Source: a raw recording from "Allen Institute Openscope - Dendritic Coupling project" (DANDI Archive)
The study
The authors use a dual-beam two-photon mesoscope to record two depths of a visual cortical area at once in awake, head-fixed mice on a wheel, to ask whether coupling between apical dendrites and cell bodies depends on how well visual input matches predictions. Mice were habituated to Gabor-patch sequences and natural movies; patterns were violated in later sessions.

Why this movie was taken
It is one of many recordings, not chosen for its content, and contains no violations. Male mouse 644972 (Rbp4-Cre;Camk2a-tTA;Ai93, 154 days), anteromedial visual area; GCaMP6f in layer 5 pyramidal neurons, brighter when calcium rises. Left panel: nominal 15 µm, aimed at apical dendrites. Right: nominal 300 µm, aimed at cell bodies. A bright cell may ghost at the same spot in the other panel (crosstalk). Blank screen 0 to 9.9 s, then 'rotate' Gabor sequences to 50.1 s (four 0.3 s images, 0.3 s blank, every 1.5 s). Recorded running speed is 0 cm/s throughout. Motion-corrected and denoised by the authors; 3 raw frames (9.5 Hz) averaged per movie frame, about 0.3 s each, so single images are barely resolved. Fixed contrast per panel, gamma 0.7; scale not recorded; view may be rotated or mirrored.

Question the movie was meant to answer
How does calcium activity in each plane behave during the blank screen and regular Gabor sequences, and is activity in the two planes related?

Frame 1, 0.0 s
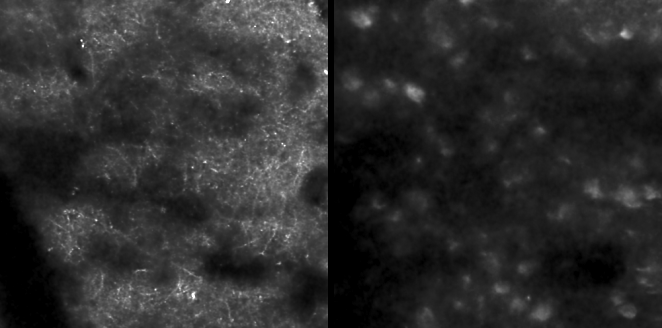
Layer 5 pyramidal neurons span the cortical depth: each cell body sends an apical dendrite upward that branches into a tuft near the pia. In other work, tufts receive long-range feedback while basal dendrites receive much of the local and feedforward drive. Backpropagating spikes can carry somatic activity up the dendrite, and tuft calcium spikes can push the soma into bursts, though the long trunk can also let the two compartments act separately. The experiment asks how tightly they are coupled, here with familiar sequences only. GCaMP6f reports calcium entry, so it follows spiking indirectly and decays over several hundred milliseconds.

The mouse is still and facing a blank screen, so any activity now is spontaneous. Near the surface, fine tuft branches form a dense mesh studded with bright points, probably short dendrite segments or branches seen end-on; blood vessels probably cause the dark bands and wedge that interrupt it. In the deeper plane, a few scattered cell bodies stand out while most are faint, which fits sparse activity. One frame cannot separate raised calcium from strong indicator expression, and the tufts cannot be traced to particular somata, so coupling must be judged from shared timing.

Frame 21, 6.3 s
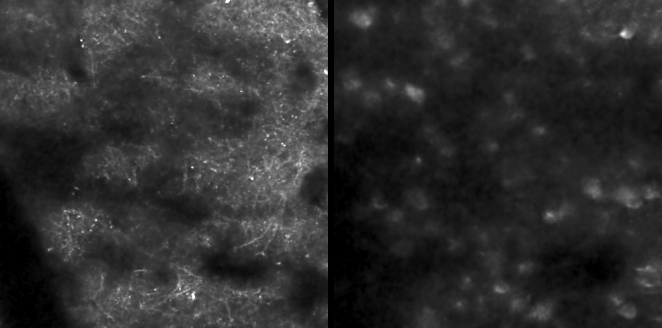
Layer 5 neurons and dendrites are active in brief, scattered bouts while the screen is blank, so this is spontaneous activity. The strongest deep event comes at 1.6 to 1.9 s, when a cell body beside a steady bright neighbour roughly doubles its signal and falls back by 2.5 s, which fits a few spikes. Around 2.2 s a short dendritic segment in the surface plane lights up, as do a few other spots some distance away, and all are back to baseline by 3.2 s. Such brief, local calcium entry could be a local dendritic spike, or a fragment of a wider tuft event caught where the branch crosses the focal plane. A thin process, probably a dendrite, becomes visible in the deeper plane at 1.9 to 2.2 s. The overlap in time is suggestive, but one shared moment cannot show coupling. A small deep point that flashes then matches a bright surface structure in position, so it is probably crosstalk.

At 6.0 to 6.3 s one deep cell body brightens beside a faint neighbour that does not, and another near the lower edge rises with it, which fits a few spikes in each. No clear tuft-wide rise accompanies them, though their tufts may lie outside the imaged plane. Most other somata, including the brightest, stay nearly constant, probably reflecting resting fluorescence.

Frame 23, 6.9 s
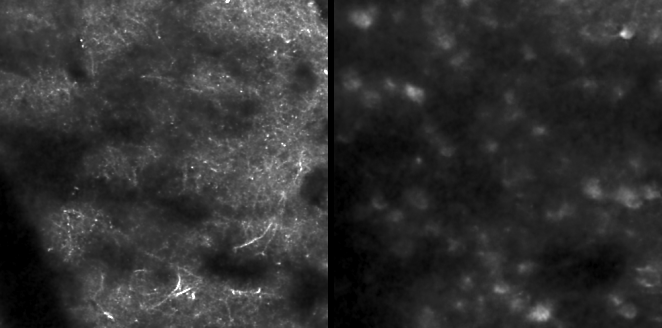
Several apical dendrite branches take up calcium together, the most widespread event so far, and still with a blank screen. Between 6.6 and 6.9 s, a long curved branch, a fork and a short horizontal stretch brighten along their visible lengths, as do separate segments beside a dark vessel and near the lower edge. A beaded branch next to the curved one barely changes, which argues against a simple focus shift. The selectivity suggests that one neuron's tuft, or a few synchronous neurons, were engaged by a tuft calcium spike or backpropagating spikes. At this frame rate, the direction of spread is unresolved.

In the same frame a deep cell body near the lower edge doubles its signal, having been flat at 6.6 s just as the dendrites were. No bright surface structure lies at the matching spot, so crosstalk is unlikely. This timing fits tuft-soma coupling, but ownership is unproven. The two somata that rose at 6.0 to 6.3 s are already falling at 6.6 s, so their activity was brief and separate from this event.

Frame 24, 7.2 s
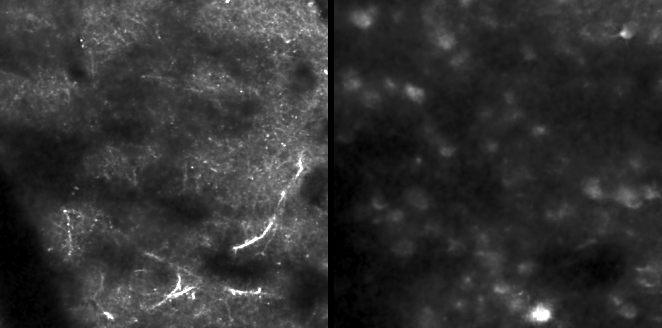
The tuft event is still growing: the same layer 5 dendrites have taken up more calcium, so either spiking continued or the event began late in the previous 0.3 s average. The curved branch is now bright along its length and lines up with the segments beside the vessel, which suggests that these are parts of one long dendrite crossing the focal plane. The fork and the horizontal stretch brighten too, a thin process leading toward the fork strengthens, and a more distant beaded branch emerges. The beaded branch next to the curved one still lags, so engagement remains selective.

The lower-edge soma that began rising at 6.9 s climbs in step with the dendrites and is now saturated, while most others stay flat; only one distant soma shows a smaller rise. No comparably bright dendrite occupies the lower-edge soma's matching surface position, so crosstalk is unlikely. A burst with tuft calcium spikes would fit this shared rise, as would backpropagation from sustained firing, but neither a common cell nor the order of activation is established.

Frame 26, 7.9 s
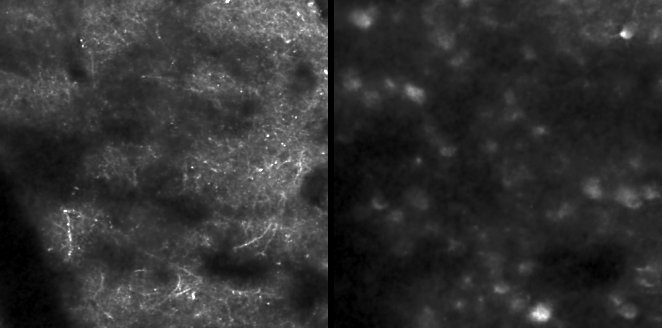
The tuft event is ending. The layer 5 dendrites that lit up together now clear their calcium together, with no sign of renewed input, and the screen is still blank. The curved branch, the fork and the horizontal stretch dim by 7.6 s and are only faintly outlined by 7.9 s. That shared rise and fall supports a common source, a single tuft or synchronous cells, and a brief bout of spiking.

The deep cell body near the lower edge stays bright at 7.6 s and is still raised at 7.9 s. Its slower decline does not exclude coupling: thin dendrites, with more membrane per volume, usually clear calcium faster, though later somatic spikes or display saturation could also contribute.

The distant beaded branch stays bright, even strengthening, as the others fade, so it probably belongs to another neuron rather than this event, as I implied at 7.2 s. By 7.9 s a short beaded process near the curved branch's far end also brightens, hinting at separate, local activity.

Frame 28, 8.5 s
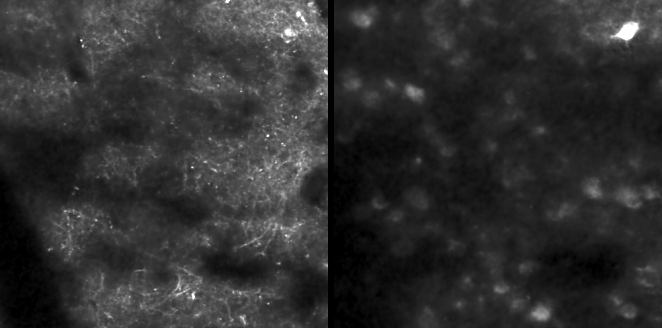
A single layer 5 neuron is now firing hard while the screen is still blank, and its deep neighbours stay flat, so this is that cell's own spontaneous burst. A compact bright spot at 7.9 s becomes a saturated cell body by 8.2 s, with short processes, probably proximal dendrites, standing out around it. Calcium is therefore entering its dendrites as well, probably through backpropagating spikes. The saturated area grows further by 8.5 s, so calcium is still rising or spreading through the cell.

The surface plane gives two clues of unequal value. A rounded spot that is faint at 8.2 s and bright by 8.5 s sits almost exactly over this soma and grows with it, so it is probably crosstalk. A short, thick process slightly to one side behaves differently: it is brightest at 8.2 s and already dimming at 8.5 s, while the soma is still growing. A ghost should follow the soma, and only a faint glow lies under this process in the deeper plane, so it is probably a real dendrite. It could be this cell's own, as its timing and position suggest, but the two are not joined in view.

Meanwhile the distant beaded branch fades sharply by 8.2 s and the lower-edge soma keeps declining, so earlier activity is clearing independently of this burst.

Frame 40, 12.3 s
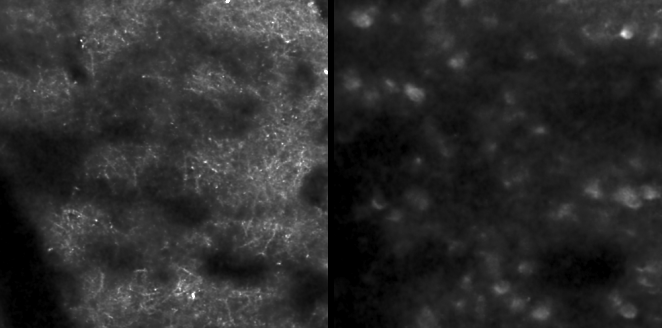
The bursting layer 5 neuron has stopped firing hard and is clearing its calcium. Its cell body has shrunk from a saturated blob by 9.1 s and is back to a compact bright core by about 10.4 s, a fall over one to two seconds that fits pump-driven extrusion plus GCaMP6f's own decay, without a comparable second burst. The surface spot over it and the short process beside it fade over the same second and are near rest by about 10 s, as expected when spiking stops, so the fade alone does not decide between coupling and crosstalk.

The Gabor sequences begin at 9.9 s, yet neither plane shows a population-wide rise through the first cycle. A small group of deep cells does brighten at 9.8 to 10.1 s: the two somata that fired together at 6.0 to 6.3 s, and another near the bursting cell. The first pair starts to rise at about 9.5 s, before the images, and already fired together in the blank, so shared internal drive explains them better than the stimulus. Familiarity, sparse tuning or receptive fields outside the patches could each explain the otherwise weak response.

At 12.3 s, one previously faint deep cell body brightens while most others stay flat, with no clear tuft event alongside. It may be responding to a patch in the second sequence, but one event cannot be separated from spontaneous firing.

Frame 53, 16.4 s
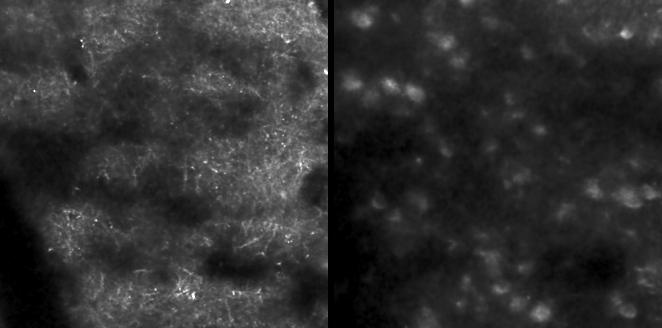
A set of layer 5 dendrites and somata becomes active together at 16.4 s, and several of the participants have been active before. Until then the deep plane is mostly quiet: the soma that brightened at 12.3 s is back near baseline by 12.9 s, one other cell fires briefly at 13.2 to 13.6 s, and one at the field's edge at about 15.1 s. Then the cell beside the steady bright neighbour lights up, as it did at 1.6 to 1.9 s in the blank, along with a weaker cell on its other side. The soma that rose modestly with the tuft event at 7.2 s also brightens, and the lower-edge soma of that event begins to rise.

Near the surface, the curved branch and the short horizontal stretch of the 7.2 s event brighten again in the same frame. The return of the same branches with the same soma makes a chance pairing less likely and a depth shift a weak explanation. Shared input to soma and tuft would fit, as would backpropagating spikes.

The event falls about 0.5 s into the fifth sequence, but comparable moments in the third and fourth show no such rise, and the earlier event came with a blank screen. The drive is therefore either an unreliable visual response or partly internal.

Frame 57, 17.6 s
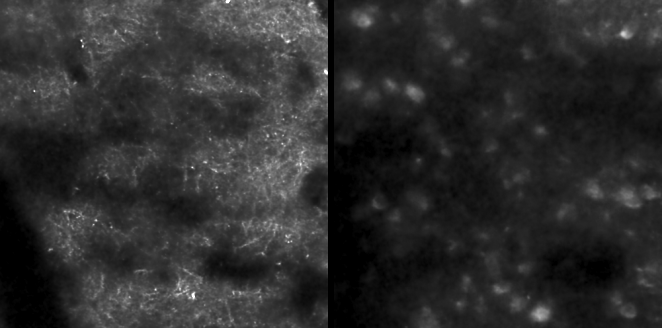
The tuft event of 7.2 s is repeating, smaller, with the same soma. At 16.7 s the lower-edge cell body brightens sharply, just as the curved branch, part of the fork, the horizontal stretch and the segment beside the vessel reach their brightest. About nine-tenths of the surface area that lights up now also lit up at 7.2 s, and both the soma and its dendrites rise less than they did then. These dendrites have no matching bright spots in the deeper plane, so crosstalk does not explain them. Two repeats with the same members and similar timing are best explained by one neuron whose soma and tuft are engaged together, by a burst with backpropagating spikes or by tuft calcium spikes. Two reliably co-active cells remain possible because the trunk is not traced. The distant beaded branch also rises faintly, so it may share some of this drive.

The dendrites dim by 17.0 s while that soma is still at its peak, and it declines through 17.6 s. This repeats the order seen after 7.2 s and fits other work, in which calcium signals rise and decay more slowly in layer 5 somata than in their dendrites (PMC6974354). The soma beside the steady bright neighbour fades too. The sixth sequence has just begun, with no renewed response yet.

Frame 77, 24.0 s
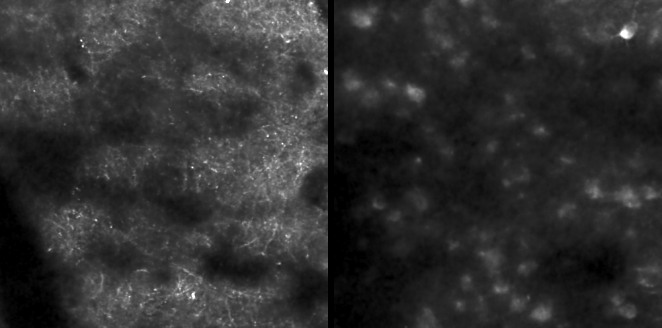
The layer 5 neuron that burst before the stimulus fires hard again, while the population as a whole stays quiet through several more sequences. Its cell body is modestly brighter from 20.5 to 21.4 s, saturates from 22.4 s with a peak at 22.7 s and short proximal processes lit around it, and is back to a bright core by 24.0 s. Calcium entry into those processes fits backpropagating spikes. Because this cell also burst during the blank screen and does not repeat its rise each cycle, intrinsic bursting or internal drive explains it at least as well as the Gabors.

The surface spot over this soma returns with the saturation and fades with it, which strengthens the crosstalk reading. The short process beside the spot brightens only weakly this time, about a third as much as at 8.2 s, although the soma saturates over a similar area. A ghost would scale with the soma, so this process looks like a dendrite that followed the first burst better than the second.

Elsewhere, one short surface segment near the lower edge flashes at 20.8 to 21.4 s and another, far from it, at 21.7 to 22.4 s. Neither has a matching deep flash, so they are probably separate dendritic events.

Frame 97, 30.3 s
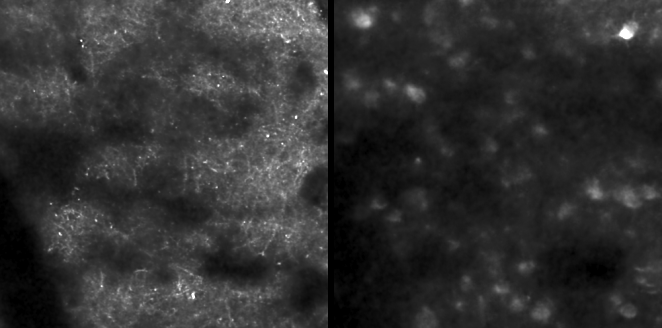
The bursting layer 5 neuron fires another full burst at 25.2 to 25.5 s, less than three seconds after the last, and is climbing again at 30.3 s. Its soma saturates as widely as during the blank screen and then clears over about two seconds. The short surface process beside it lights up strongly again, brightest at 25.2 s and fading first, as at 8.2 s. That order and its weak showing at 22.7 s argue against a ghost and fit a dendrite that follows some bursts more than others. In the same frames a second deep soma, far across the field, roughly triples its signal and falls within a second. Shared input is possible, but one coincidence cannot show it.

A cell near the lower edge then peaks at 26.2 s, and one at that edge at 26.8 s; both are dimmer by 28.0 s. These rises fall at different phases of the 1.5 s cycle, so they favour independent or internally driven firing over a response locked to one pattern.

Near the surface, several scattered points brighten at about 29 s, including a cluster beside the dark wedge, and partly fade by 30.3 s. No comparable deep flash accompanies them, so they are probably local dendritic events or tufts of cells outside the deeper plane. Another point stays raised from about 26 s for some four seconds, too long for one brief transient: repeated local calcium entry or a small depth shift could explain it.

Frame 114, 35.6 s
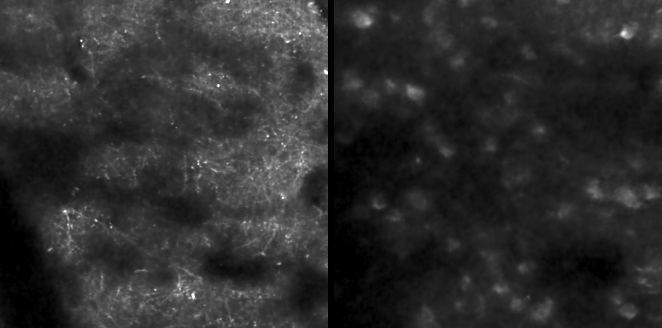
The bursting layer 5 neuron saturates once more at 30.6 to 30.9 s, and then other cells fire one at a time before several surface dendrites brighten together. The distant soma that fired with it at 25.5 s rises with it again, so the two may share input. The short surface process beside the burster rises about half as much as in the strongest bouts, which again fits variable engagement. The burster then clears its calcium over the next few seconds.

The cell that brightened at 12.3 s does so again, more strongly, at 31.8 s. A bright soma that has mostly been steady flares to saturation at 33.4 s and is near baseline by 35.6 s, so its strong resting fluorescence did not mean it was silent. The faint surface glow over it is probably crosstalk. A thin process in the deeper plane, probably a dendrite, brightens at 33.7 to 34.7 s and fades, but its cell body cannot be identified.

At 35.6 s, near the start of a sequence, the beaded branch beside the dark wedge, which also rose at 7.9 s, and short central segments light up without a comparable deep flash. Tuft input or spikes from cells outside the deeper plane would fit. Several somata change outline in the same frame, however, so a small depth shift may contribute. No response repeats each cycle.

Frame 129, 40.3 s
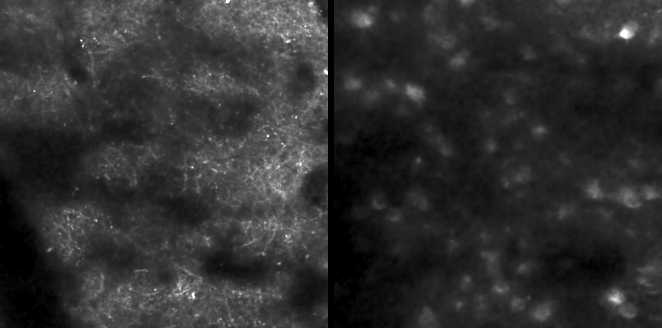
The bursting layer 5 neuron fires two strong bouts in quick succession, while most of its neighbours stay near baseline. Its cell body is saturated at 36.2 to 36.6 s, shrinks to a small bright core by 37.8 s, then saturates again at 38.8 to 39.1 s and is declining by 40.3 s. The clear trough between the peaks shows that calcium entry restarted rather than simply clearing slowly. There is no matching third rise in the next sequence, so internal drive or intrinsic bursting still fits better than a response to every sequence, although an unreliable visual response remains possible.

The short surface process that lit strongly with this cell at 8.2 and 25.2 s stays at rest through both bouts. Both are somewhat smaller bursts, so spikes may have failed to invade the dendrite or to trigger calcium entry there, if the process belongs to this cell. The spot over the soma still appears, as crosstalk should.

The surface dendrites that lit up at 35.6 s are dim by 36.6 s, so that event was brief and shows no tie to the burst. A branch near the dark vessel brightens at 37.8 s, when the soma is in its trough, and fades by 38.8 s. These two signals can thus occur apart, perhaps because they belong to different cells.

At 40.3 s a lower-edge soma brightens abruptly, without a comparable surface flash.

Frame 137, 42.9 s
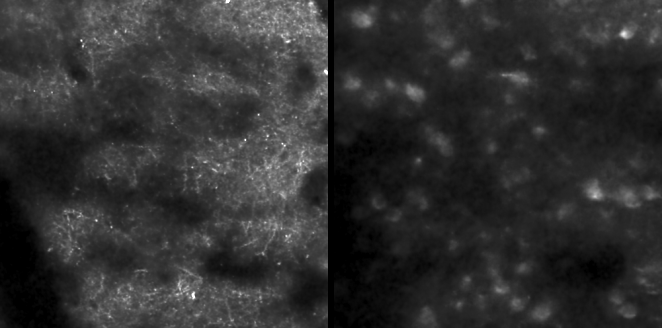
Layer 5 neurons keep firing in small, short-lived groups, and one cell is building up activity along with its dendrite. At 40.7 s two neighbouring deep somata brighten together and have largely faded by 41.6 s, which fits a few spikes each, perhaps from shared input. Both have fired before, one with the tuft events at 7.2 and 16.7 s and the other at 12.3 and 31.8 s, and they do not repeat this rise at the same phase of the next sequence.

From about 41.3 s the thin process that lit up in the deeper plane at 34.0 s strengthens gradually, then doubles at 42.9 s along with a broader body at its end. This is probably a proximal dendrite joined to its soma, with backpropagating spikes driving calcium into both. The matching surface position does not brighten, so crosstalk is unlikely. An elongated soma begins to rise at 42.9 s, as does the distant soma that fired at 25.5 and 30.9 s, too close to sequence onset to be readily called a response to its first image.

The tufts show no comparable widespread rise, so these somatic events have no visible surface partner. Meanwhile the lower-edge soma that fired at 40.3 s and the bursting neuron clear their calcium.

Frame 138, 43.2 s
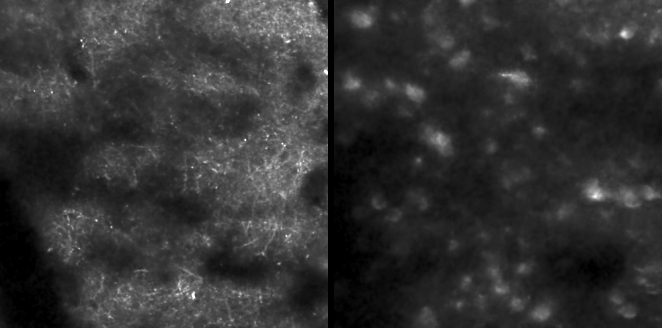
The small co-active group seen at 42.9 s reaches its peak, one of the broadest deep activations so far. Three layer 5 cells lead it. The distant soma that fired at 25.5 and 30.9 s brightens most, the elongated soma more than doubles within 0.3 s, and the soma joined to the thin process fills in further. That process rises by about half in the same frame, peaking with its soma rather than ahead of it. Joint dendritic and somatic calcium entry fits added spikes that invade the proximal dendrite, although the order of activation is unresolved. A few other somata rise weakly, while many cells between them stay flat, which argues against a depth shift.

The peak comes about 0.3 s into this sequence, late enough for a response to its first image. The process began strengthening before onset, however, and the distant soma has fired at other phases, so internal drive probably contributes to the group's activity.

The surface dendrites show no matching rise. The active tufts may lie outside that plane, or somatic firing may not be strongly engaging them; in other work, about 40% of layer 5 somatic events fade before reaching the distal tuft (PMC6974354).

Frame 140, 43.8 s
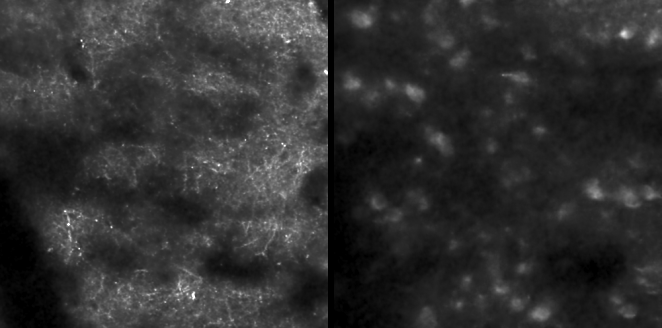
The small group of layer 5 neurons has stopped firing hard and is clearing calcium, while a surface dendrite now becomes active on its own. The elongated soma, the distant soma that led the group and the soma joined to the thin process all dim from 43.5 s, although the sequence's images continue. If the group was responding to the first image, its response was brief. The thin process falls in step with its soma rather than ahead of it, so the faster dendritic fall seen in the tufts does not hold clearly here; proximal dendrites may clear more slowly than fine tuft branches.

Near the surface, the beaded branch beside the dark wedge starts to brighten at 43.5 s and stands out along its length by 43.8 s. It joined the tuft event at 7.2 s late and rose faintly at 16.7 s, but now rises while the other branches of that event stay at rest, so it probably belongs to another neuron. No deep flash matches its position, so crosstalk is unlikely. Local tuft input or backpropagating spikes from an unidentified cell would fit. A soma at the deep field's edge also brightens at 43.8 s, but it is far from this branch, and one coincidence cannot link them.

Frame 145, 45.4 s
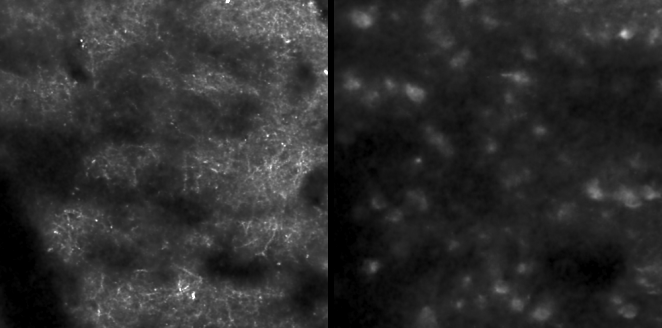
The small layer 5 group does not re-form as a whole when the next sequence starts at about 44.4 s, but one member fires again. The elongated soma fades through 44.4 s and stays dim, and the distant soma is flat, which weakens the idea that they were answering the first image and favours internal drive, though an unreliable visual response remains possible. The soma joined to the thin process falls until 44.1 s, then rises again with its process to a smaller peak at about 45.1 s. Clearance cannot produce a second rise, so this cell has resumed spiking, and calcium again enters its proximal dendrite.

The beaded branch beside the dark wedge dims by 44.1 s and has merged back into the mesh by 44.4 s. That brief calcium entry fits one short dendritic event. The soma at the deep field's edge peaks at about 44.1 s and then fades, so the two overlap without showing any link.

At 45.4 s a different deep cell brightens abruptly, after barely showing at 45.1 s, which suggests a fresh bout of spikes. Its matching surface position has no bright structure, so crosstalk is unlikely. A few short surface segments brighten too, but they are scattered and cannot be assigned to it.

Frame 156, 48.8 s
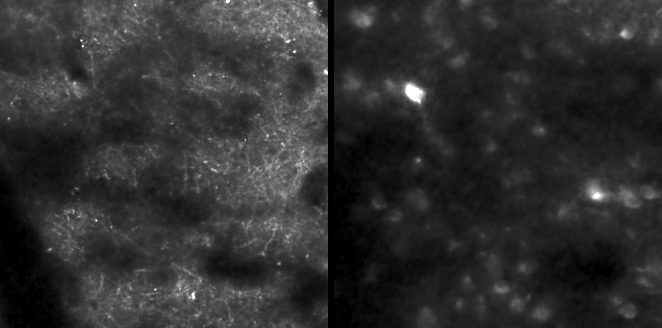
Two layer 5 neurons fire hard almost together at 48.8 s, after about three seconds of weaker, scattered activity. A cell body that holds steady resting fluorescence through 48.2 s saturates within 0.6 s, and a thin line now runs from it toward the elongated soma that fired at 43.2 s. That line could be a proximal dendrite invaded by backpropagating spikes, although glow from the saturated soma may contribute. The elongated soma itself stays at rest, so the burst does not recruit it.

The second, distant soma is the one that fired at 25.5, 30.9 and 43.2 s, each time with a different set of partners, so its coincidence with this burst may be chance rather than shared input. Both rises come late in a sequence, around the final image or blank, and do not appear at that phase in the previous cycle, which favours internal drive.

A surface patch brightens almost exactly over the saturated soma, so crosstalk is likely, and there is no tuft-wide event. A short surface segment flashes alone at 47.0 to 47.3 s.

The soma that flashed at 45.4 s is near rest by 46.0 s, so a few spikes are likelier than a sustained bout. The soma joined to the thin process clears more slowly.

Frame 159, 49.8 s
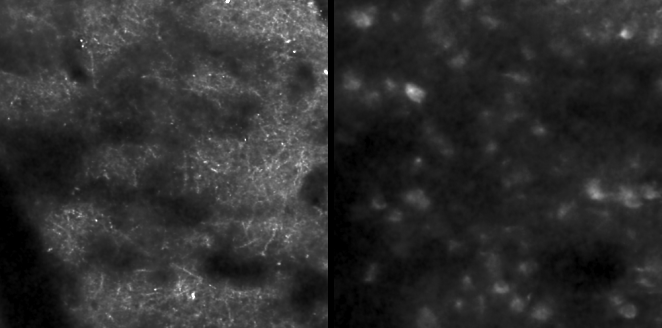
Both layer 5 neurons have stopped firing hard and are clearing calcium, even though the last Gabor sequence is now running, so its images are not sustaining their activity. The saturated soma dims steadily from 49.2 s but is still raised at 49.8 s. The more distant one loses its bright core by 49.5 s. This one-second decline fits calcium extrusion and GCaMP6f decay after a brief burst.

The surface patch over the first soma fades in step with it and is nearly gone by 49.5 s, which strengthens the crosstalk reading. The faint line beside that soma also fades, while the elongated soma it pointed toward stays at rest. A line that comes and goes with the burst fits either a dendrite of the bursting cell or glow from it, and does not link the two cells.

From 49.5 s the small soma that flashed at 45.4 s brightens again, more weakly, and the thin process is slightly raised; a rounded cell follows by 49.8 s. The tufts show no matching widespread rise, so this weak deep activity has no visible surface partner.

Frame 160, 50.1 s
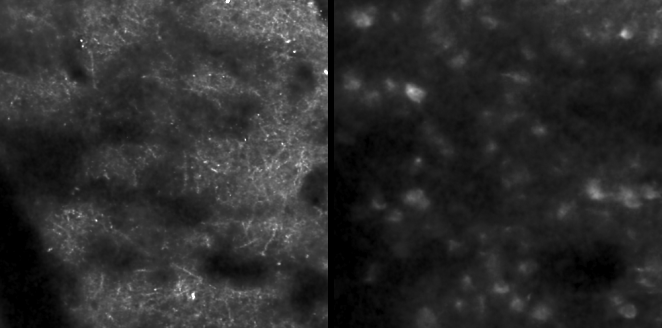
The layer 5 network is mostly returning to its sparse resting state as the last Gabor sequence ends. The small elongated cell that flashed at 45.4 and 49.5 s loses most of its remaining signal, which fits a few spikes followed by calcium clearance, and the soma that burst at 48.8 s keeps declining. The rounded cell that began brightening at 49.8 s still rises slightly, so single cells continue to fire. Most other somata hold their brightness and outlines, so a depth shift is a weaker explanation. Near the surface, the beaded branches and mesh barely change, so these deep changes have no visible dendritic partner.

Over the whole recording, single cells and small groups fired during both blank and sequences, with no rise that reliably repeated each cycle. The best sign of coupling is the pair of tuft events at 7.2 and 16.7 s, in which largely the same dendrites rose with the same lower-edge soma. The bursting neuron gives a second clue: a short surface process beside it lit strongly with two of its six bursts, less with two and not at all with two. Many other events appeared in only one plane. That fits coupling that depends on the strength of firing, but also tufts and somata belonging to different cells, which this movie cannot fully separate.

